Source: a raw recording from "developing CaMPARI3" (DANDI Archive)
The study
CaMPARI is a fluorescent calcium sensor that violet light converts permanently from green to red while calcium is high. Its fluorescence also dims reversibly on binding calcium, the opposite sign to GCaMP. To develop CaMPARI3, CaMPARI1 and candidate variants were expressed in mice with viral vectors and compared by two-photon imaging in vivo.

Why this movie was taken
It is one of many recordings made to compare variants. Living mouse phpV12-6 (P60, sex unknown) expresses CaMPARI1 variant 12 after retro-orbital injection of a PHP.N-capsid virus. Visual cortex, about 70 µm deep by the recording's name, 950 nm excitation, during visual stimulation of unstored type and timing. Left: fluorescence. Right: same area, the fall below each pixel's 85th percentile in this clip, in noise units (1 black, 23 white), so dimming appears white. 150 frames, 0–59.6 s, from raw frames 1–1800 of 9640, 12 averaged per frame (about 0.4 s); smoothed in time and space, more strongly in space on the right. A 172x172 px crop of 512x512, enlarged 2-fold, chosen using the authors' traces, so not random. No motion or bleaching correction stated; noise, movement, bleaching, stray light or vessel shadows can show. Scale not recorded.

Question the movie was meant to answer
Does this variant's fluorescence change over time in visual cortex, and if so where, when and in which direction?

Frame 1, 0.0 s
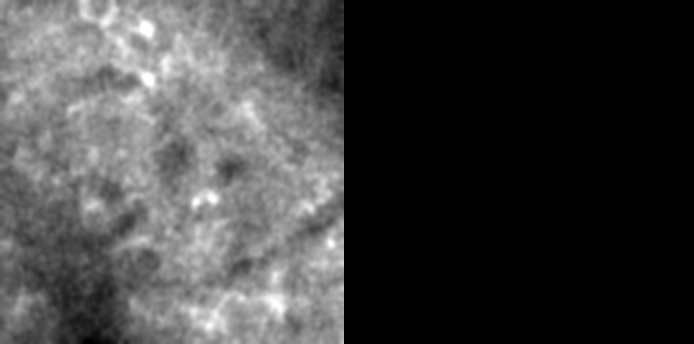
This is superficial visual cortex in a living mouse. At about 70 µm it is probably layer 1 or its border with layer 2, where apical dendrites and incoming axons form a dense felt with few cell bodies. A PHP.N-capsid virus has delivered CaMPARI1 variant 12, and the sensor fills this neuropil as a fine, continuous glow. A small ring at the edge of the field is probably a soma with sensor in its cytoplasm but little in its nucleus. Small dark gaps are probably unlabelled cells, nuclei or capillaries, and the broader dark zones probably vessels or their shadows.

When synaptic input or spikes open calcium channels, calcium should bind the sensor and dim it reversibly, then brightness should recover as pumps and exchangers clear the calcium. Permanent conversion needs violet light, which is not described here, so the test is whether visual activity produces dimming, and in which compartments.

Now no region of tissue has fallen measurably below its own bright level: the dimming map is empty throughout. That fits low resting calcium across the neuropil and cells, but early frames would also sit near their brightest if the sensor later bleaches, so one frame cannot establish rest.

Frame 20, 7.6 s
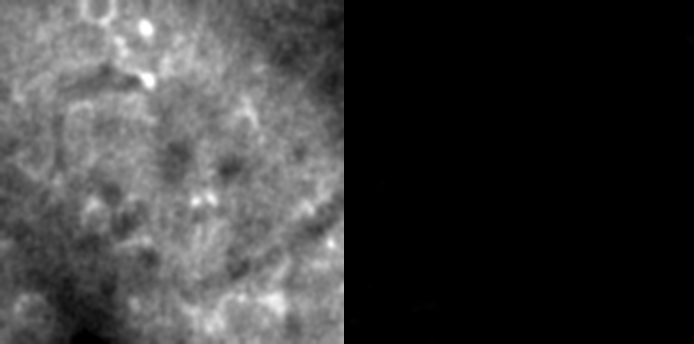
The sensor is already losing fluorescence across this patch of cortex. The mean falls by about 6% in 7.6 s, more than half of that in the first 2 s, and the loss reaches neuropil on every side with no soma leading. The dimming map stays almost empty because it counts only falls below each pixel's own 85th percentile, so its blankness does not show calcium at rest. A drop that is steepest when recording starts and slows within seconds suggests bleaching as scanning begins, perhaps with the tissue settling. Strong calcium entry across the whole network would need a shared trigger, and stimulus timing is unknown. Sparse spikes could still pass unseen, because a single spike's calcium may be too small or brief to dim this sensor above noise after averaging.

A narrow dark channel through the neuropil becomes sharper by 7.6 s, probably a capillary entering focus as the brain shifts slightly in depth.

Several further ring-shaped profiles, with a brighter rim around a dimmer centre, are probably somata. In other work the layer 1/2 border of mouse visual cortex lies near 120 µm (PMC7092962), so at a nominal 70 µm they are probably layer 1 interneurons, although the border is possible if the depth is inexact.

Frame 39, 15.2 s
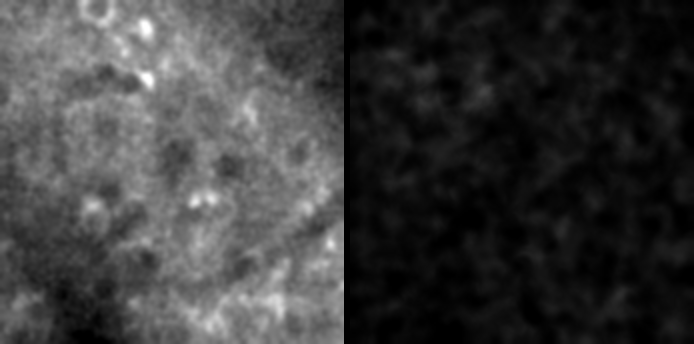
The cortex goes on losing sensor fluorescence at nearly the same pace as before, another 5% or so from 7.6 to 15.2 s, almost everywhere at once. What is new is only that the loss becomes visible in the dimming map: it is empty at 8.8 s, shows faint flecks by 10 s and a diffuse haze by 14–15.2 s, slightly stronger in neuropil around the upper capillary. This is not a biological onset, since a steady decline would cross its 85th percentile after about 15% of the clip, near 9 s. No soma stands out.

A shared rise in neuropil calcium from many active axons and dendrites could dim the sensor this widely, but the fall has run on from the first frame without a start or a pause that would suggest a response. Slow bleaching fits better, with some drift: the left-hand capillary channel has blurred and the upper one looks more broken, so the focal plane has probably moved. Recovery would favour calcium; continued loss, bleaching or drift.

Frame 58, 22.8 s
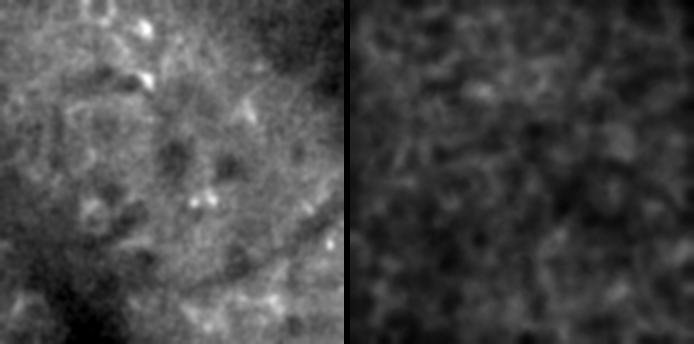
The sensor keeps losing fluorescence throughout this patch of cortex, and no region shows a sustained recovery. The diffuse dimming deepens gradually from 15.2 to 22.8 s, without a sharp onset and across neuropil on both sides of the vessels. Calcium raised by brief spiking should be cleared within seconds, letting the sensor brighten again. This slow, shared loss therefore leans towards bleaching or drift, although a sustained rise in neuropil calcium remains possible.

The strongest persistent dimming lies at the end of the upper capillary, beside a bright compact structure. It fluctuates but clearly strengthens from about 20 s. Local calcium in a process there could cause this, but tissue displacement at such a steep bright–dark border is likelier. The focal plane is probably still moving: the long channel at lower right, probably a vessel, becomes more continuous, while the ring-shaped soma at the upper edge loses part of its rim. No soma dims convincingly apart from its surroundings, so cell-specific spiking is not resolved.

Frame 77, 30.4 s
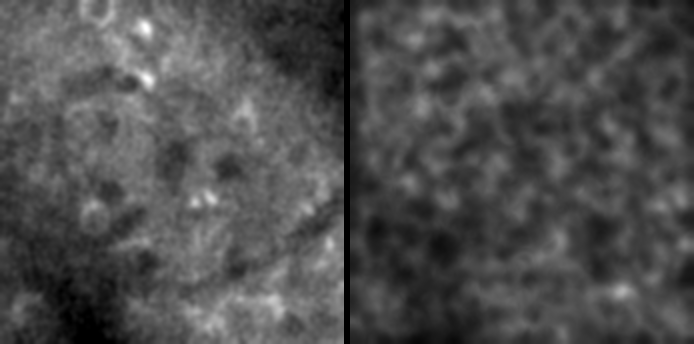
The sensor is still losing fluorescence across nearly all the neuropil, but the loss is slowing: about 2% from 22.8 to 30.4 s, half the pace of the preceding interval. No area shows a lasting recovery. The dimming stays weakest over the dark, sensor-poor zone at lower left, probably a vessel or its shadow, as expected if the loss scales with the amount of sensor. A shared decline that scales with brightness and decelerates strengthens the case for bleaching, with drift contributing, though a sustained rise in neuropil calcium is not excluded.

The focus at the end of the upper capillary peaks near 27 s, then falls back by 28.8 s, so its strengthening was not lasting. Another focus, at the edge of bright neuropil below the lower-right vessel, is already distinct at about 23 s, persists through the interval and is clearest at 30.4 s. Local calcium in a process could explain it, but its place on a steep brightness border again favours tissue displacement.

The upper soma's rim is fuller again, and a small dark gap appears below the upper capillary, which suggests the focal plane is still shifting. No soma dims separately from its surroundings.

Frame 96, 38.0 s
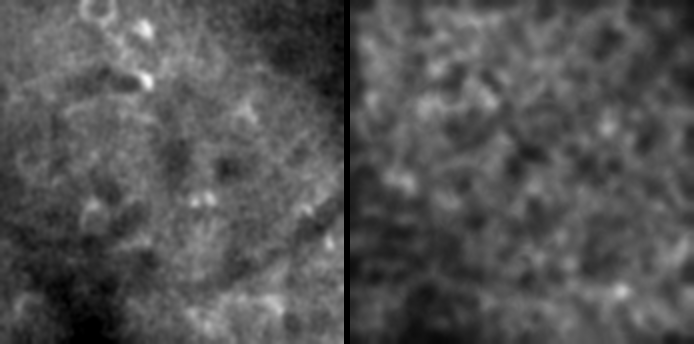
The cortex shows no lasting recovery of sensor fluorescence. The shared loss has slowed to about 1% over these 7.6 s, and between roughly 34 and 37 s the mean even rises by less than 1% before falling again. That brief rise is not centred on any soma or on the brightest neuropil, so it does not look like calcium being cleared from active cells. The dimming remains weakest over the sensor-poor zone at lower left. Calcium from brief bursts should have been cleared by now, so bleaching with some drift remains the simplest account.

The clearest local change is along the lower border of the upper capillary. From 31.6 s, two patches of neuropil flanking a less-dimmed gap stay dimmer than their surroundings, fluctuating but still present at 38.0 s. Sustained calcium in processes beside the vessel could do this. So could a small displacement or widening of the vessel, which would move its dark lumen over labelled neuropil, as their place along the capillary's edge suggests; these frames cannot distinguish the two.

The focus below the lower-right vessel weakens and returns at the same place, without steady growth. The small gap below the upper capillary has disappeared again, consistent with shifting focus. No soma dims separately from its surroundings.

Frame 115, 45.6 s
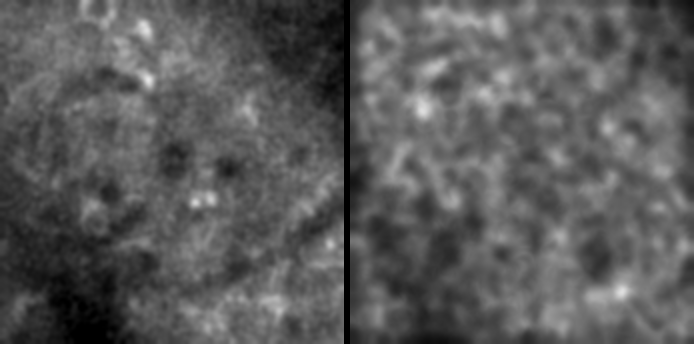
The cortex still shows no lasting recovery of sensor fluorescence; the shared loss deepens by about 1.6% from 38.0 to 45.6 s, mainly in the neuropil. The sensor-poor zone at lower left remains least affected. More than 40 s of slowing decline without a clear rebound is hard to explain by brief spiking, and bleaching plus drift remains the simplest reading.

The two patches beside the upper capillary persist but vary separately: the one nearer the bright compact structure is strongest at 43.2–44.4 s and weak by 45.6 s, when the other is near its own peak. Independent calcium changes in neighbouring processes could do this, but the patches still follow the vessel border. The tissue moves only slightly: the field continues to creep by a small fraction of a recorded pixel, and the upper soma keeps its place while parts of its rim brighten and fade, as a small change in depth would produce. The gaps in mid-field neuropil, probably unlabelled cells or capillaries, sharpen, which fits the same cause.

The focus below the lower-right vessel is strongest at 43.6–44.4 s and weaker by 45.6 s, and its cause is unresolved. No soma dims separately from its surroundings.

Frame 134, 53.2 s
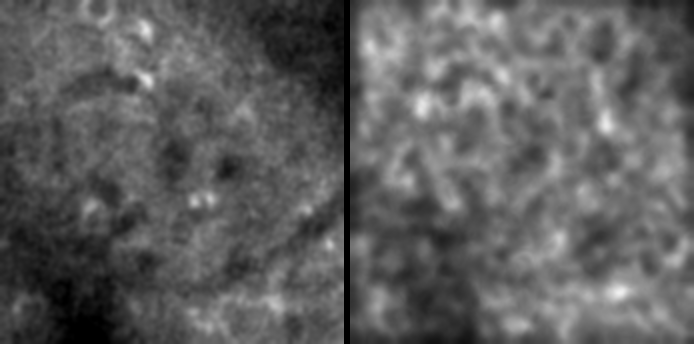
The sensor in this patch of cortex still shows no lasting recovery. The shared loss amounts to only about 1% over this interval, and from 52 s the mean turns slightly upward. The long, slowing loss supports bleaching plus drift over brief spiking, but does not exclude sustained calcium.

The two patches along the upper capillary weaken and return in the same places: the one farther from the bright compact structure peaks near 49.6 s, about 7% below its usual share of the field's brightness. Their fixed position at the vessel border fits repeated small displacements or changes in vessel width, though fluctuating calcium in neighbouring processes is possible. The focus below the lower-right vessel also persists.

Another focus stands out in the upper-right neuropil, flickering before becoming strongest near 53.2 s, where a small bright, branched structure, probably a process, has faded. That matches the sign expected for calcium, but the fall is only about 5%, no deeper than many arbitrary neuropil patches show in the noise, and the structure also looks more diffuse, so it may be leaving focus. Similarly, the lower-left soma keeps a bright cap while much of its ring becomes faint by 53.2 s, yet as a whole it stays within about 4% of its surroundings. Cell-specific calcium therefore remains unproven.

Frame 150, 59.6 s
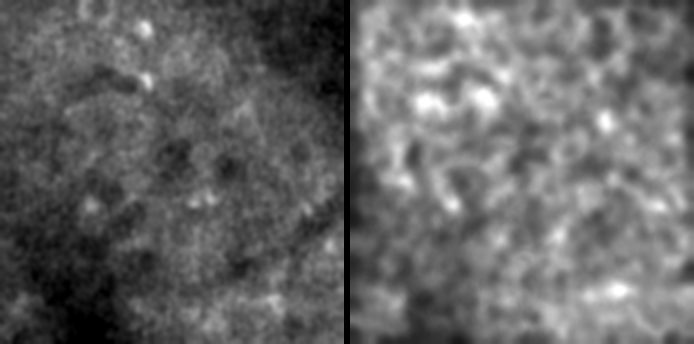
The sensor's largest shared change here is a brief rise and fall late in the clip: fluorescence peaks near 54 s, drops by almost 2% between 54.4 and 56 s, recovers slightly by about 57.6 s and declines to the end. The drop reaches every part of the field and is at least as strong in the sensor-poor zone at lower left as in the neuropil, so a small brain movement or a change in collected light explains it better than calcium entry. Average dimming rises only gradually at the end; the harsher mottle at 59.6 s, including the brighter patches beside the upper capillary, is largely extra noise in the last frame.

The upper-right focus weakens after about 54 s, as the small bright process there becomes clearer at 56.4–57.6 s, then returns as the process fades at 59.6 s. Calcium binding and clearance would reverse like this, but the change is within the ordinary scatter of neuropil patches apart from the noisy last frame, and a dark, rimmed profile, probably a cell, sharpens nearby, so changing focus is enough to explain it. Oblique streaks beside the lower-left soma persist, hugging the borders of unlabelled gaps, which again favours displacement.

Overall, this patch has dimmed by about 23% since the first frame, fastest at the start, and no soma shows a convincing calcium response.

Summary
In superficial visual cortex, probably layer 1 or its border with layer 2, virally delivered CaMPARI1 variant 12 fills a felt of dendrites and axons and a few ring-shaped somata. Activity should open calcium channels, and calcium binding should dim the sensor until pumps and exchangers clear the ion.

Fluorescence falls from the first frame and almost everywhere: by about 6% at 7.6 s, 11% at 15.2 s, 18% at 30.4 s and 23% at 59.6 s. The loss is fastest at the start, slows throughout and is larger where there is more sensor, so it is weakest over the sensor-poor zone at lower left, probably a vessel or its shadow. There is no lasting shared recovery, only fluctuations of 1–2% (such as a rise to 54 s and fall by 56 s) that are not centred on cells. Bleaching, with some drift, fits this better than spiking.

Local foci fluctuate on top: along the upper capillary (from about 20 s, paired from 31.6 s), below the lower-right vessel (from about 22 s) and in upper-right neuropil (53.2 and 59.6 s). The tissue crept by about half a recorded pixel and shifted in focus. The two clearest somata stay within about 4% of their surroundings.

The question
Partly answered. The fluorescence does change, and downward, as a slow shared loss from 0 s. The map's apparent onset near 9–10 s is not real, because a steady decline crosses its 85th-percentile reference at about that time. Bleaching is likely but not proven. A deeper recording from the same mouse, also taken from its first frame, drops fastest at the start too, but loses only about 6% in a minute; clips from other mice range from no loss to 24%. In published CaMPARI1 imaging at 950 nm, bleaching had to be removed before responses were measured (PMC9871923).

A calcium response is not demonstrated here. In clips from two other mice with the same variant, one cell-sized spot falls about 8% below its surroundings for several seconds and recovers. The same measurement finds no such event in this patch. The upper-right focus (53.2–59.6 s) is within the scatter of arbitrary patches except in the noisy last frame. Without stimulus times, a visual response cannot be identified.

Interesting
1. Two neuropil patches flanking the upper capillary dim repeatedly in the same places, partly independently (45.6, 49.6 s). Changing vessel diameter, displacement or calcium in perivascular processes could do this. Correcting the sideways drift removes only a small part, so a depth shift or vessel widening is likelier than sideways motion; confidence is low. A plasma dye plus a calcium-insensitive fluorophore would separate these.

2. A small branched structure in upper-right neuropil, probably a process, fades at 53.2 s, clears at 56.4–57.6 s and fades again at 59.6 s. It could be a dendrite or axon with transient calcium, but focus changed and the fall is near noise; confidence is very low. Fast volumetric imaging with a second, red calcium indicator could test it.

3. The compact structure at the end of the upper capillary seems to resist fading only because it is too bright for the display at first. Once it is within range, from about 38 s, it fades at roughly the tissue's rate, so it probably contains sensor: a strongly expressing process or a perivascular cell. Autofluorescent material is not excluded. Emission spectra, imaging of uninfected mice and cell-type staining of the same site would help.

